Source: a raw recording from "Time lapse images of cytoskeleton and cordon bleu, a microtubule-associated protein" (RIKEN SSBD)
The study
The authors ask how microtubules affect condensate formation and actin assembly by the actin nucleator Cobl (cordon-bleu) at epithelial junctions. They combine cell imaging with assays on purified proteins; this is one of the latter, with no cells.

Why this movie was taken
It is one of a set of TIRF filament-severing assays; the others use no Cobl, 200 nM Cobl, 400 nM Cobl, or 400 nM Cobl plus microtubules. Grey shows rabbit skeletal muscle actin filaments (20% Alexa Fluor 488-labelled), polymerized at 0.5 µM in the chamber for 15 min and washed. At about the start of recording, the solution was replaced with 100 nM purified full-length mouse FLAG-Cobl, which is unlabelled and not visible. No microtubules or actin monomer were added. NEM-inactivated myosin on the glass tethers filaments; 0.5% methylcellulose, room temperature. Single field, 82 µm wide, 0.16 µm per pixel; 91 frames, 10 s apart, 0 to 15 min. The paper describes 30 min of observation; whether this file is a part of it or was thinned in time is unknown. Images are lightly smoothed at one fixed contrast, without bleach or drift correction, so dimming or shifts may be technical. Brightness is not comparable between movies.

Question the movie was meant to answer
Does 100 nM Cobl alone sever preformed actin filaments?

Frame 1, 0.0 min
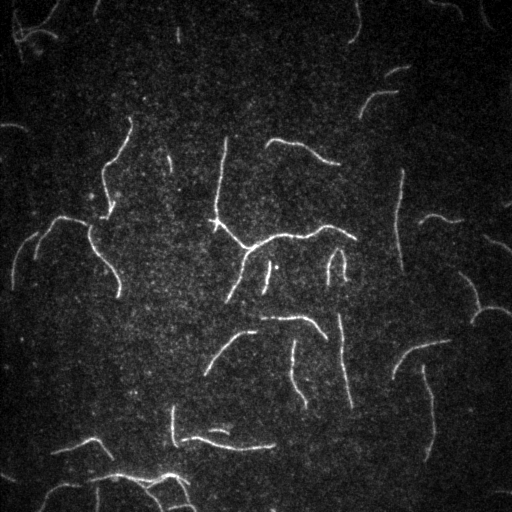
Each line is an actin filament, a two-stranded helix of subunits with a fast-exchanging barbed end and a slower pointed end, tethered at intervals by inactivated myosin that cannot walk. Cobl carries three actin-binding WH2 domains near its C-terminus; in other work these nucleate filaments from monomers, and WH2-containing Cobl constructs can also sever filaments. With monomer washed out, there is little to support new assembly, so the test is whether 100 nM Cobl breaks existing polymer. Severing should open a gap inside a continuous filament and create two new ends; simple depolymerization should only shorten filaments from their ends, which dilution alone can cause.

At the start, the filaments are mostly long and continuous, from about 3 µm to more than 15 µm, and their gentle curves fit semiflexible polymers pinned at scattered points. The forks near the centre and the thicker network at the lower edge are probably overlapping or partly bundled filaments, since no branching factor was added. A few narrow interruptions already exist, for example in the arched filament at left and near one end of a central filament. These could be shear breaks, neighbouring separate filaments, sparse labelling or very early cuts, so they serve as the baseline rather than evidence of Cobl activity.

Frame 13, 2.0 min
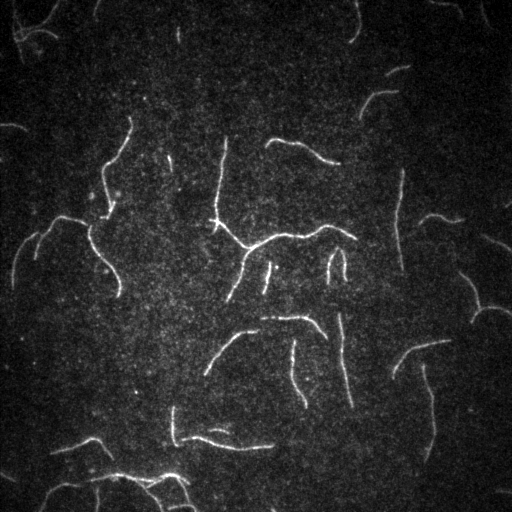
The actin filaments stay intact through the first two minutes with 100 nM Cobl. The long filament running through the central fork, the straight filaments beside it and the thicker lower network keep their length and course, and I see no convincing new gap inside a continuous filament. The interruptions present at the start have not clearly widened, so they still count as baseline. Any Cobl bound along the filaments is therefore not breaking them often at this dose, though slow or rare severing remains possible.

The ends are also nearly still. In other work, a free ADP-actin barbed end without monomer loses several subunits per second, enough to remove over 1 µm here, and no such general shortening is visible. Probably some monomer remains, or myosin tethers or Cobl itself slow subunit loss; these frames cannot separate those explanations.

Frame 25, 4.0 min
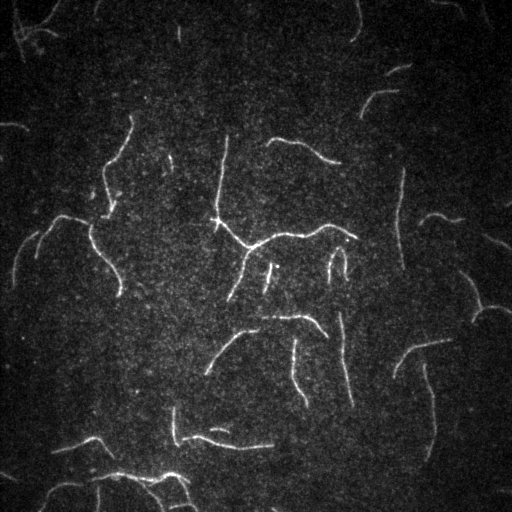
The actin filaments remain unsevered at 4 minutes with 100 nM Cobl. The forked central filaments and the long straight ones keep their continuity, and no lasting new gap opens along them. The small hairpin-shaped filament below the central one has a thin spot at its bend, about a third as bright as its arms. It was there at the start and has not changed, so it is a baseline interruption, probably two filament tips nearly touching or a poorly labelled stretch. The broken-looking end of the arched filament below the fork has not spread either.

Subunits do leave some ends, but slowly. The short filament below the fork, a little over 5 µm long, has lost about 0.3 µm from its upper end while its lower end holds, and two filaments just above the lower network have each drawn back a similar distance at one end. That is roughly 0.5 subunits per second. A bare barbed end loses 3.6 per second without monomer (PMC10692737) and a pointed end only 0.14 (PMC6876572), so these are either quick pointed ends or barbed ends slowed by residual monomer, tethering or Cobl. Most other ends stay still.

A labelled particle also settles near the end of the long central filament, and no filament grows from it. Rare or delayed severing is still possible.

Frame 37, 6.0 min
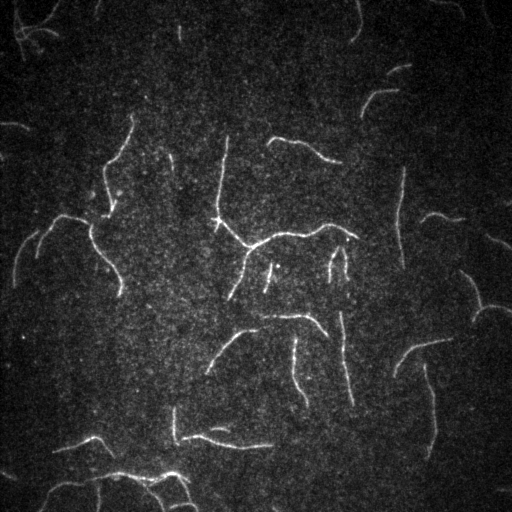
The actin filaments still show no clear severing after 6 minutes in 100 nM Cobl. The forked central filaments and the long straight ones stay continuous. The thin spot at the hairpin's bend keeps the same contrast with its arms as at the start, so nothing has been cut there. The steady notch probably marks two filaments that nearly meet. Sharp bending strains subunit contacts and could favour breakage, but a cut there should leave a gap that deepens or widens.

End loss continues at the same few ends. The short filament below the fork has now lost nearly half a micrometre from its upper end while its lower end has not moved, and the two filaments above the lower network have each lost about half a micrometre from one end. Loss from one end alone fits a polar filament whose two ends exchange subunits at different rates, although a tether or bound Cobl at the quiet end would look the same.

The filaments' general slight dimming is probably bleaching, because most of their lengths hardly change.

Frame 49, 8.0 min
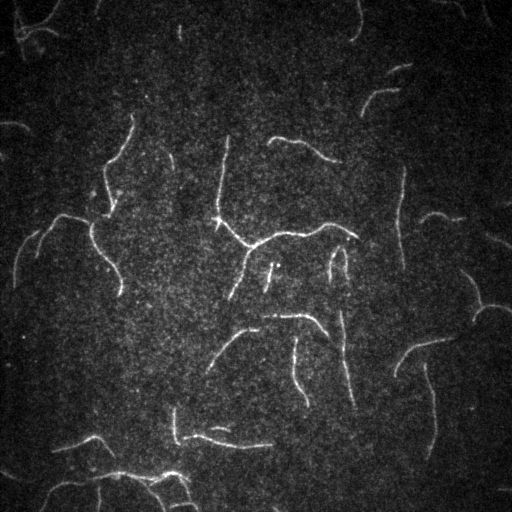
The filaments remain unsevered through 8 minutes in 100 nM Cobl. The forked central filaments and the long straight ones stay continuous, and no new gap opens and persists. The hairpin's bend keeps its original thin spot, and the patchy end of the arched filament below the fork has not spread.

A few ends keep losing subunits. Two filaments above the lower network are now about 0.6 µm shorter at one end, and the upper end of the short filament below the fork has lost about 0.5 µm. Their other ends are still, so disassembly is slow and confined to one end of each.

Roughly 350 µm of filament is in view, so no clear cut in 8 minutes puts severing probably below about 0.1 per 100 µm per minute. A possible reason comes from known structures: WH2 domains bind the barbed face of actin, which inside a filament is covered by the next subunit and exposed only on the last subunits of the barbed end (PMC4506460). Cobl would then have to wait for that contact to loosen, which may be rare at this dose. The movie cannot show whether Cobl is bound without cutting or scarcely bound at all.

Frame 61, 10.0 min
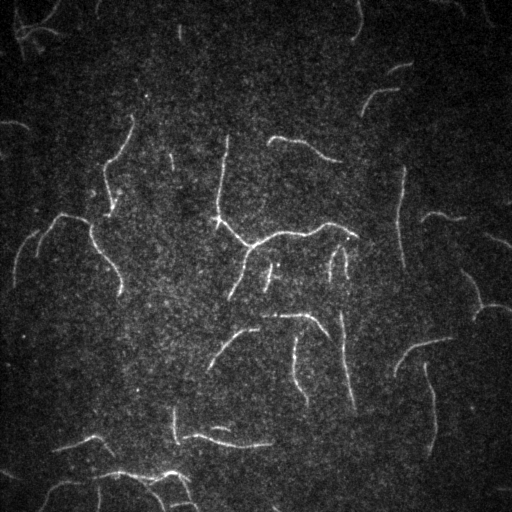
The actin filaments come through 10 minutes in 100 nM Cobl without a certain cut, but the first weak places appear. In a long filament near the field's edge, beside the hooked one, a stretch that was already the dimmest part drops from about 0.4 to 0.2 of the brightness of the piece beyond it. One arm of the hairpin also begins to fade at a single spot about a third of the way up, more than the actin next to it. Such local loss could be a break starting to open, one strand lost from a pair of overlapping filaments, or uneven bleaching. Only persistence and widening would decide.

The central fork and the long straight filaments keep their continuity. The short filament below the fork is still nearly 5 µm long, although a free barbed end could by now have lost about 6 µm at the known 3.6 subunits per second (PMC10692737), so its ends remain largely protected. The two filaments above the lower network have almost stopped shortening, as if their retreating ends had reached a tether or another block.

That stability limits the test: if a cut filament is tethered on both sides and its new ends lose few subunits, the gap could stay below the roughly 0.25 µm that light resolves.

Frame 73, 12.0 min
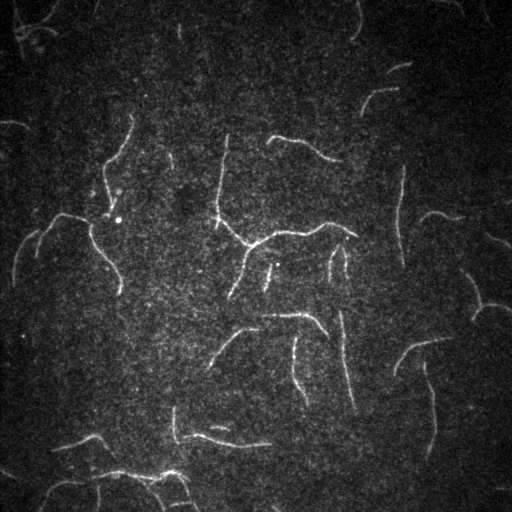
Filaments now begin to break in 100 nM Cobl. In the peaked filament just above the lower network, a stretch that was as bright as its neighbours until about 9.5 minutes fades to a quarter of the actin on its inner side by 12 minutes. It leaves a gap of about 0.5 µm, with a piece shorter than 1 µm still attached to the glass beyond it. The long filament beside the hooked one also opens at its thin stretch, cutting off an end piece of about 2 µm. Actin on both sides survives, so this is an internal break and not shortening from an end. Bleaching is an unlikely cause, because half a micrometre holds nearly 200 subunits and dozens of dyes, while the adjacent actin fades far less. Cobl severing is a natural explanation, but spontaneous or light-induced breakage would look the same here.

The central fork and the long straight filaments remain whole.

One bright particle lands about 1.5 µm from the lower end of the filament above the left arch between 10.0 and 10.3 minutes and then stays fixed. It arrives within two frames while the nearby filament loses no visible length, so it is probably a labelled actin aggregate settling from solution, not a severed piece. No filament grows from it. Elsewhere the lower end of the arched filament below the fork has begun to retreat, losing about half a micrometre in this interval.

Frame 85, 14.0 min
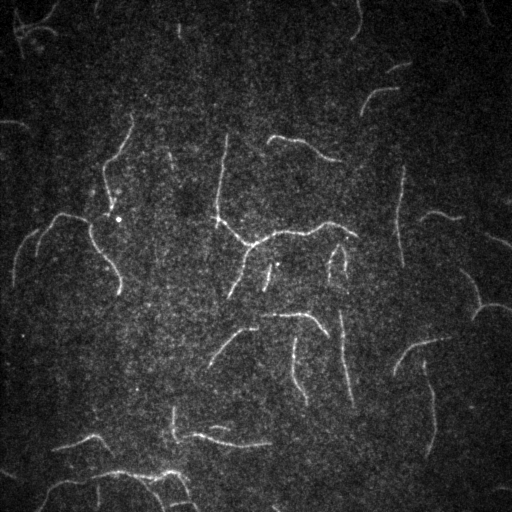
The two new breaks persist through 14 minutes in 100 nM Cobl. The gap in the peaked filament above the lower network widens slightly to about 0.6 µm, and the long filament beside the hooked one has lost almost all signal at its opening. The pieces stay in line on both sides. The myosin tethers probably hold them, so a cut neither lets the fragments drift away nor lets a bent filament spring straight. Unchanged bends elsewhere are therefore weak evidence against hidden cuts.

Other weak places are advancing. The fading spot in one arm of the hairpin is down to about half the brightness of the actin beside it, and a thin strand in the lower network is fading at one point faster than its neighbouring stretch. Neither is yet a clear gap. The central fork and the long straight filaments stay continuous.

The arched filament below the fork has now lost close to 1 µm from its lower end, and the upper end of the short filament about 1 µm. Two visible breaks in roughly 350 µm over 14 minutes is about 0.04 per 100 µm per minute, all of it late. Whether Cobl causes them needs the no-Cobl and higher-dose movies.

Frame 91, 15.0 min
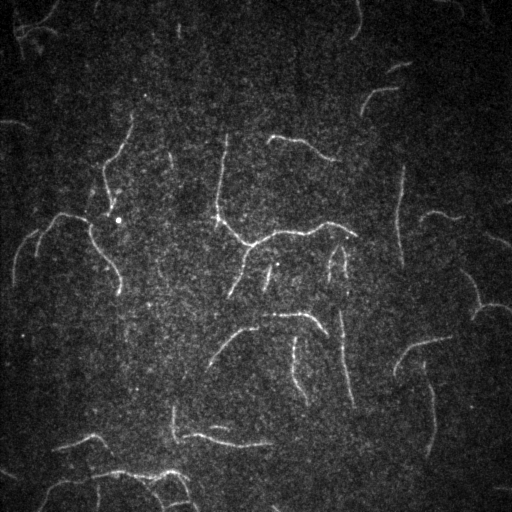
The recording ends at 15 minutes in 100 nM Cobl with a small number of filaments broken. The peaked filament above the lower network has a gap of about 0.7 µm with a short fragment beyond it, the long filament beside the hooked one is open for most of a micrometre, and a thin strand of the lower network has now parted as well. In each, actin remains on both sides and the gap is close to background. One arm of the hairpin has a deep notch that may be a fourth cut, but some signal still bridges it.

Most filaments, including the central fork and the long straight ones, are still whole. Several look beaded, and with only one subunit in five labelled, random dye spacing and bleaching probably produce much of this speckling, so a dim stretch alone is not a cut. The three breaks differ because they deepen over minutes and reach background.

For this field, actin in 100 nM Cobl breaks rarely and late, about three times in roughly 350 µm over 15 minutes. A delay of around 10 minutes could mean that Cobl must accumulate on the filament, that a break must lose subunits before it can be seen, or that light damage builds up. This movie alone cannot separate these, nor show where Cobl is bound.

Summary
Actin filaments, held at intervals by inactivated myosin, were challenged with 100 nM Cobl, whose WH2 domains bind actin. In other work, a WH2-containing Cobl fragment severs filaments (PMC4559358). A cut should divide a continuous filament and create two new ends, whereas depolymerization removes subunits from existing ends. At 0 min most filaments were long and continuous, with a few interruptions already present, including a thin spot at the hairpin's bend that never changed. For about 9 minutes no new gap opened in an isolated filament. Between about 10 and 12 min the peaked filament above the lower network and a long filament near the field's edge broke internally. By 15 min a strand of the lower network had also parted, and one arm of the hairpin was deeply notched. The gaps persisted and mostly widened to between half and one micrometre, while the fragments stayed tethered in line. The central fork and the long straight filaments stayed whole.

End loss was slow and usually limited to one end. The short filament below the fork lost about 1 µm from its upper end, at a steady 0.5 subunits per second, while its lower end held. Two filaments above the lower network lost about 0.6 µm each in the first 8 minutes and then stopped. A bright particle settled near a left filament between 10.0 and 10.3 minutes, and no filament grew from it. General dimming is probably bleaching.

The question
In this field, preformed filaments in 100 nM Cobl break rarely and late: about three visible internal breaks, possibly four, in roughly 350 µm over 15 minutes, or about 0.06 per 100 µm per minute. The 8, 10, 12 and 15 min frames show it best, at the peaked filament and at the edge filament beside the hooked one. Slow end shortening does not count as severing.

The movie answers the question partly. Judged by the same criterion, the companion fields have many more new internal gaps by 15 min, about 14 with 200 nM and 20 with 400 nM Cobl in similar or smaller filament lengths. I saw no comparable gaps in the no-Cobl field, although its filaments wander too much for the same count. Weak dose-dependent severing by Cobl is therefore the likely reading. With one field per dose and so few events here, spontaneous or light-induced breaks are not excluded, and cuts held closed by tethers would be missed.

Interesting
1. The breaks come after about 10 minutes, not from the start. Cobl may need to accumulate on the filaments, a cut may need to lose subunits before it can be resolved, or damage by light may build up. Confident of the timing of visible gaps, unsure of the cause. Test with labelled Cobl, and with illumination delayed until 10 minutes.

2. Several filaments lose subunits from one end only, at roughly 0.5 per second. This lies between the 0.14 reported for bare pointed ends (PMC6876572) and the 3.6 for bare barbed ends (PMC10692737). It could be fast pointed-end loss, or a barbed end slowed by residual monomer or Cobl. Confident of the shortening; unsure of the cause. Test by marking polarity and comparing end loss with and without Cobl, in buffer of known monomer concentration.

3. The hairpin fades in one straight arm and not at its bend, so strain does not obviously choose the weak point. Low confidence, because its bend was thin from the start and it may be two filaments. Test with filaments bent by flow, with dual-colour labelling and a Cobl titration.

